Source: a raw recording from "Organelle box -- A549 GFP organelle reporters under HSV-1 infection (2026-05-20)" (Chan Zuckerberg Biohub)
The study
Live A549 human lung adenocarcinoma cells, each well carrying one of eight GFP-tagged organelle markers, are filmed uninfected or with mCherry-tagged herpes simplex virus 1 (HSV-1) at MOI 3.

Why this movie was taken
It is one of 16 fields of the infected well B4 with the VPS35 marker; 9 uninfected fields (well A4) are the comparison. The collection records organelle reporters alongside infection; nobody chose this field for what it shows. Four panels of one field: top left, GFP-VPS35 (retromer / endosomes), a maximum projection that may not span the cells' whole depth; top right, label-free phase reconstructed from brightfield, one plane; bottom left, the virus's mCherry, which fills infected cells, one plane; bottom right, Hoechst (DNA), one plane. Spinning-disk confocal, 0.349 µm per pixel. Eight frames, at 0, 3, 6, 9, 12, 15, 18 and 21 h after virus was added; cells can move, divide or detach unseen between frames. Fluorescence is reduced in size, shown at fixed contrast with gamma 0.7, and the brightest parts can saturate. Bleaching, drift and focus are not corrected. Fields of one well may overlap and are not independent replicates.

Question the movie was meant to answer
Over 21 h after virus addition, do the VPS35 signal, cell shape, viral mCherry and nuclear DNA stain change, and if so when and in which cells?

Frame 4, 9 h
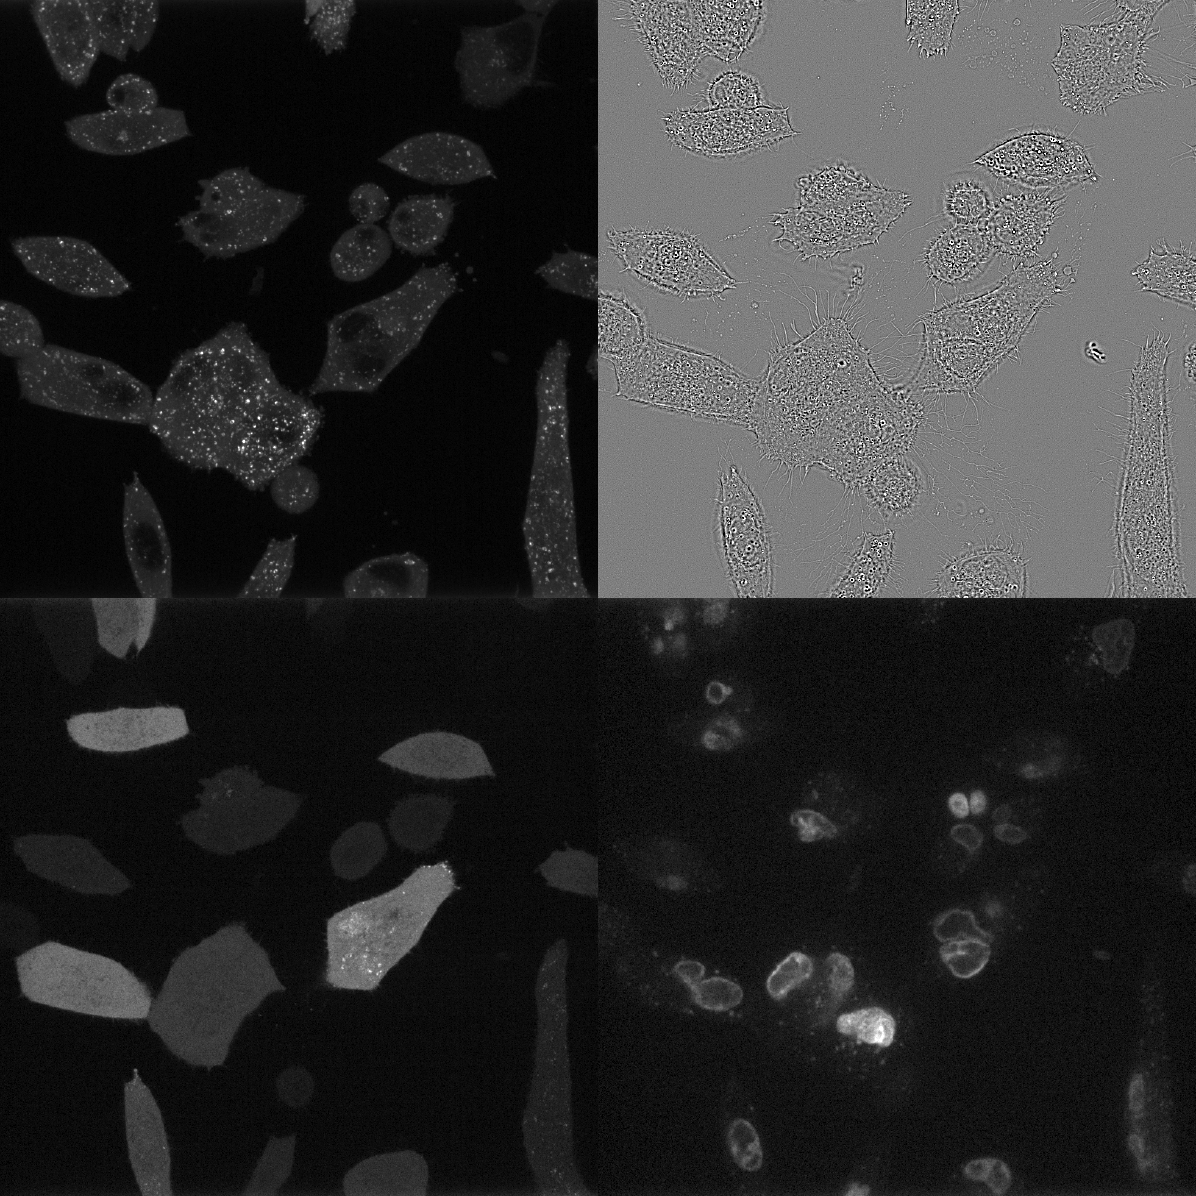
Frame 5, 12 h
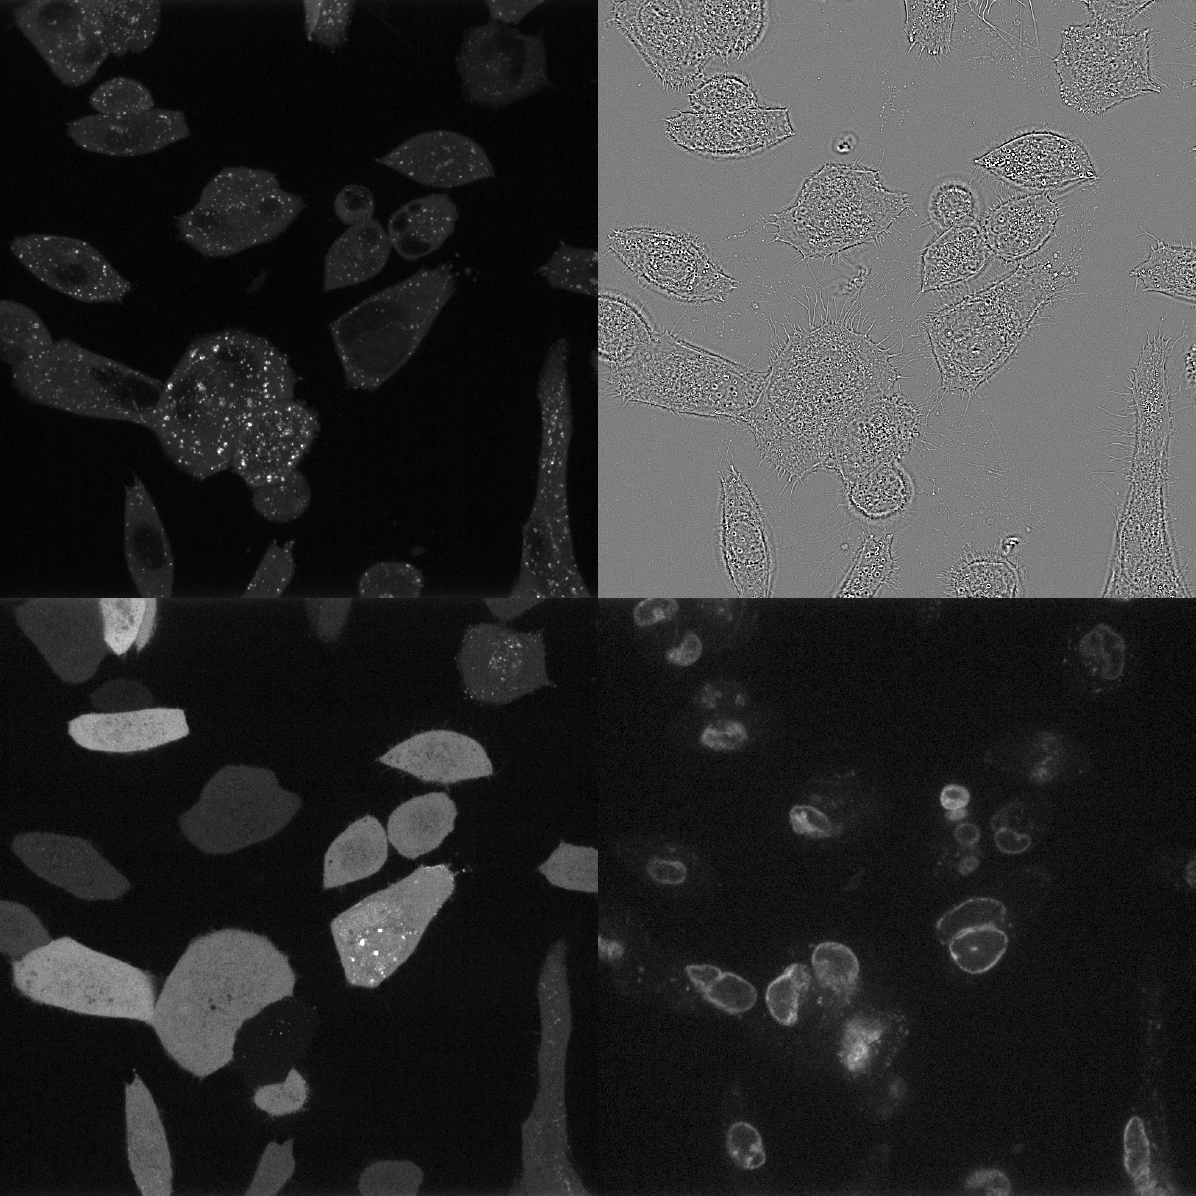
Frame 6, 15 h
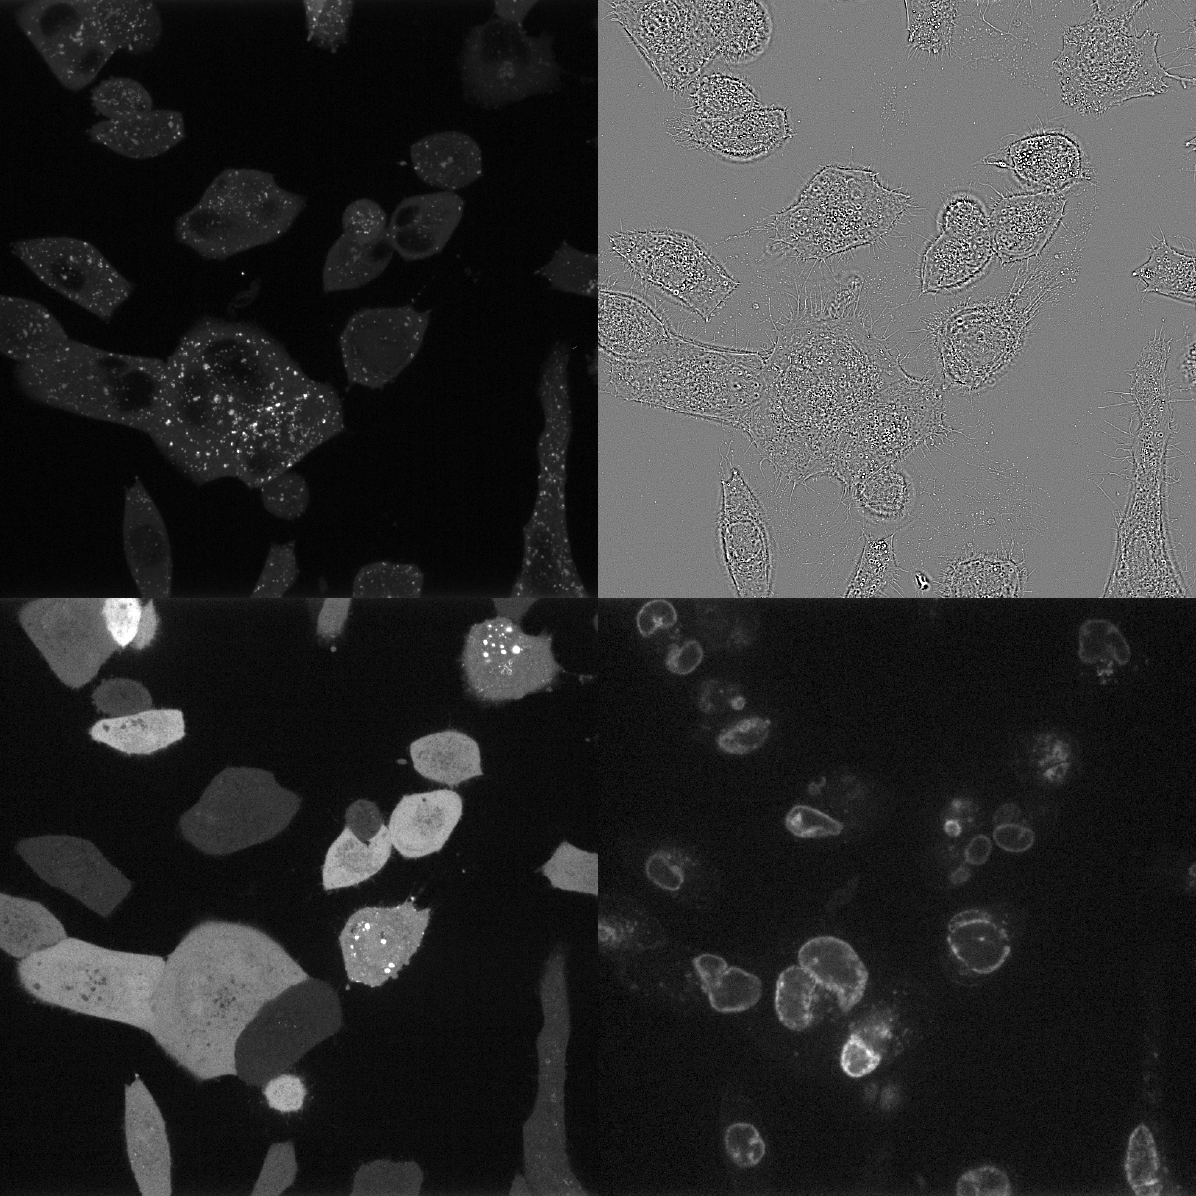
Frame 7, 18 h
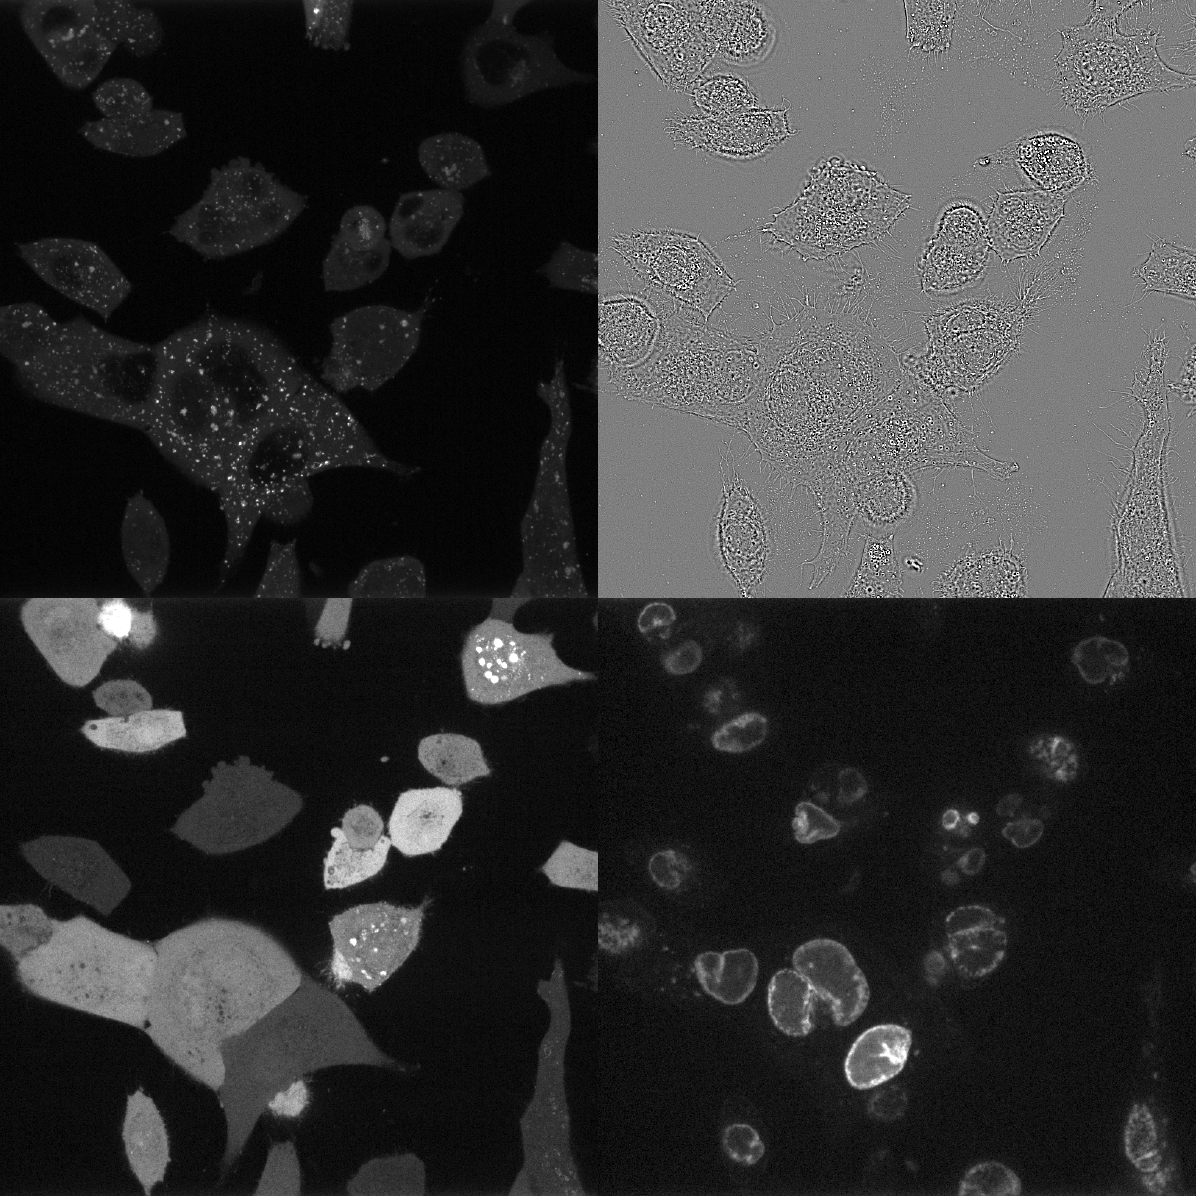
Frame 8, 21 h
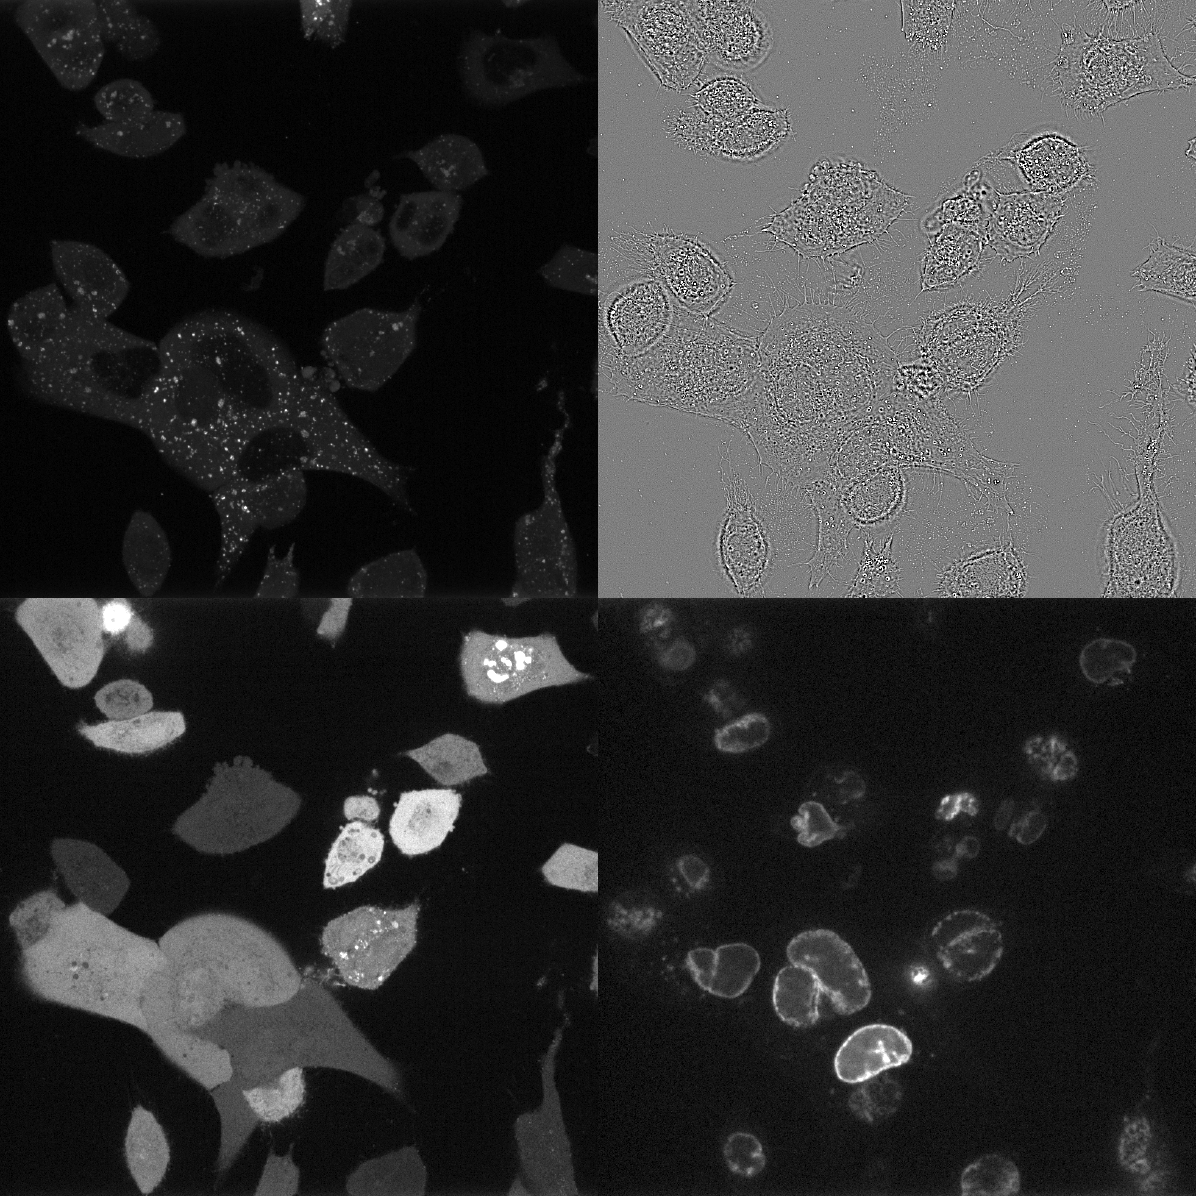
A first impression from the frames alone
MCherry bodies grow into a few large, apparently merged masses inside the nuclear outline. Seen: small mCherry puncta over and around the nucleus on weak diffuse signal at 12 h, then bright bodies within the nuclear outline at 15 h that become larger and fewer by 21 h. The Hoechst rim stays visible. Inference: this looks like coarsening or fusion of nuclear condensates. Candidates are assembly sites, replication-compartment-associated reporter, or aggregated tagged protein; lysosomal reporter fits the position poorly. The background says only that mCherry fills infected cells, so discrete nuclear bodies are not explained. The 3 h interval cannot separate fusion from growth of some bodies and loss of others, and the brightest parts may saturate.

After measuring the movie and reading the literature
Red viral-reporter clumps enlarge inside an infected nucleus
In 11 of 79 reporter-positive nuclei at 15 hours the red signal of herpes simplex virus collects into several bright spots instead of only spreading evenly; in one of the ten such nuclei examined closely, the spots clearly became both larger and fewer by 21 hours, as they would if they grew together, but what they are made of is unknown.

The tests that would identify these bodies cannot be run here: the construct is unnamed, mCherry is one plane, there is no capsid or replication marker, and 3 h steps cannot show fusion.

What is seen is real. The upper-right cell has no mCherry until 9 h, puncta at 12 h, and then bright bodies inside the Hoechst rim. At a fixed step over local background they number 11, 13 and 7 at 15, 18 and 21 h, while total area goes from 26 to 55 to 74 um2 and the largest from 8 to 12 to 25 um2. Growth holds at all cut-offs. The fall in number is confined to 18-21 h and nearly disappears at the lowest cut-off. Aligned neighbours at 18 h sit on single lobed masses at 21 h, which fits merging, but bodies growing until they touch would look the same. Up to 77% of body pixels are saturated, and reduced, single-plane images could add to the apparent joining; they would not create separate spots that are visible at 12 h without saturation.

The first reader's sequence needs a correction. Some 12 h puncta belong to a juxtanuclear group with modest VPS35 excess, which nuclear bodies lack. Not all early puncta became nuclear masses.

Across four infected fields of one well, 11 of 79 mCherry-positive nuclei at 15 h and 7 of 81 at 18 h carry at least three spots; 59 and 61 carry none. Two uninfected fields have no spot above the same cut-off. Some spotless nuclei have as much or more diffuse signal than spotted ones, so reporter amount alone does not decide it. Growth with loss of number is clear in only 1 of 10 nuclei boxed. Three bodies in a B_4_4 nucleus grow in place, and bodies in the second main-field nucleus do not grow from 15 to 21 h. I therefore withdraw any general claim of coarsening.

The best explanation, inferred at about 50%, is late nuclear aggregation of an mCherry-bearing structural protein. Tagged VP26 is known to aggregate in nuclei according to tag, cell line and time. Against it, most infected nuclei are smooth, so aggregation of freely diffusing mCherry remains a serious rival. Replication compartments also merge and enlarge, but these bodies are late and fill only part of the Hoechst-poor interior.

The nearest opened paper, PMC3432071, already describes such aggregates in fixed cells. What is left is a time series in a few living nuclei with an unidentified reporter, so interest is low until the construct is known.

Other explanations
1. Diffusible mCherry aggregating, or misfolded protein in nuclear quality-control (VICE-like) inclusions: about 28%. For: strong diffuse signal, minority of nuclei. Against: juxtanuclear puncta; VICE domains were described at 2-3 h (abstract). Not separable without the construct.
2. Reporter marking coalescing replication compartments: about 12%. For: EYFP-ICP4 compartments fall in number and enlarge at 6-9 h and do not stay spherical. Against: these bodies are late, small within a larger Hoechst-poor interior, and missing from most infected nuclei with a Hoechst rim.
3. Material above or below the nucleus (lysosomal or other): about 7%. Against: no VPS35 excess, little Hoechst excess, inside the rim at three times. No z-stack of mCherry, so not excluded. The separate juxtanuclear grains could include such material, since Hoechst grains were there by 6 h before mCherry.
4. Saturation, display or focus artefact: about 3% for the bodies, but considerably more likely as a contributor to apparent merging and to areas at 21 h.

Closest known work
Nearest, PMC3432071 (opened): fluorescently tagged VP26 forms large nuclear aggregates with capsid proteins; 25% of nuclei at 6 h and 70% by 10 h for GFP-VP26 (with gD-mRFP), few and late for mRFP-VP26 and wild type; large ones can look made of smaller entities. Same: nuclear, irregular, a subset of cells. Differs: Vero cells, fixed time points, known construct. Left as new: only the 3-hourly following of single living A549 nuclei.
PMC8123221 (opened): live EYFP-ICP4 replication compartments fuse, fall in number and enlarge at 6-9 h. Differs: known viral factor, z-stacks every 10 min, earlier.
PMC12716837 (opened in part): nuclear capsid clusters (assemblons) in mutants, juxtanuclear assembly compartments. Differs: cryo-imaged U2OS cells.
PMC2752995 (abstract only): VICE domains hold putative misfolded protein; early.
PMC2913958 (abstract only): VP26-mutant recombinant with nuclear capsid aggregation.

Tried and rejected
- Coarsening as a general behaviour: rejected. At +45, counts at 15, 18, 21 h were 16, 15, 7 in the main nucleus, but 19, 14, 16 in the second main-field nucleus (area 36.2 to 30.4 um2), 12, 10, 14 and 13, 6, 3 in two B_4_5 nuclei (the last because diffuse signal saturates), 8, 6, 6 in a B_4_4 nucleus, and 20, 15, 21; 10, 17, 18; 18, 11, 10 in three B_4_10 nuclei. My earlier B_4_10 series of 16, 14, 8 did not hold with a box on that nucleus.
- B_4_4 nucleus at x 218: 4, 4, 4 bodies at +45, area 11.2 to 19.9 um2, growth in place rather than fusion.
- Thresholds as multiples of nucleoplasmic intensity failed through saturation.
- Boxes were hand-set and some include cytoplasm; the census counts puncta over or under the nucleus too.

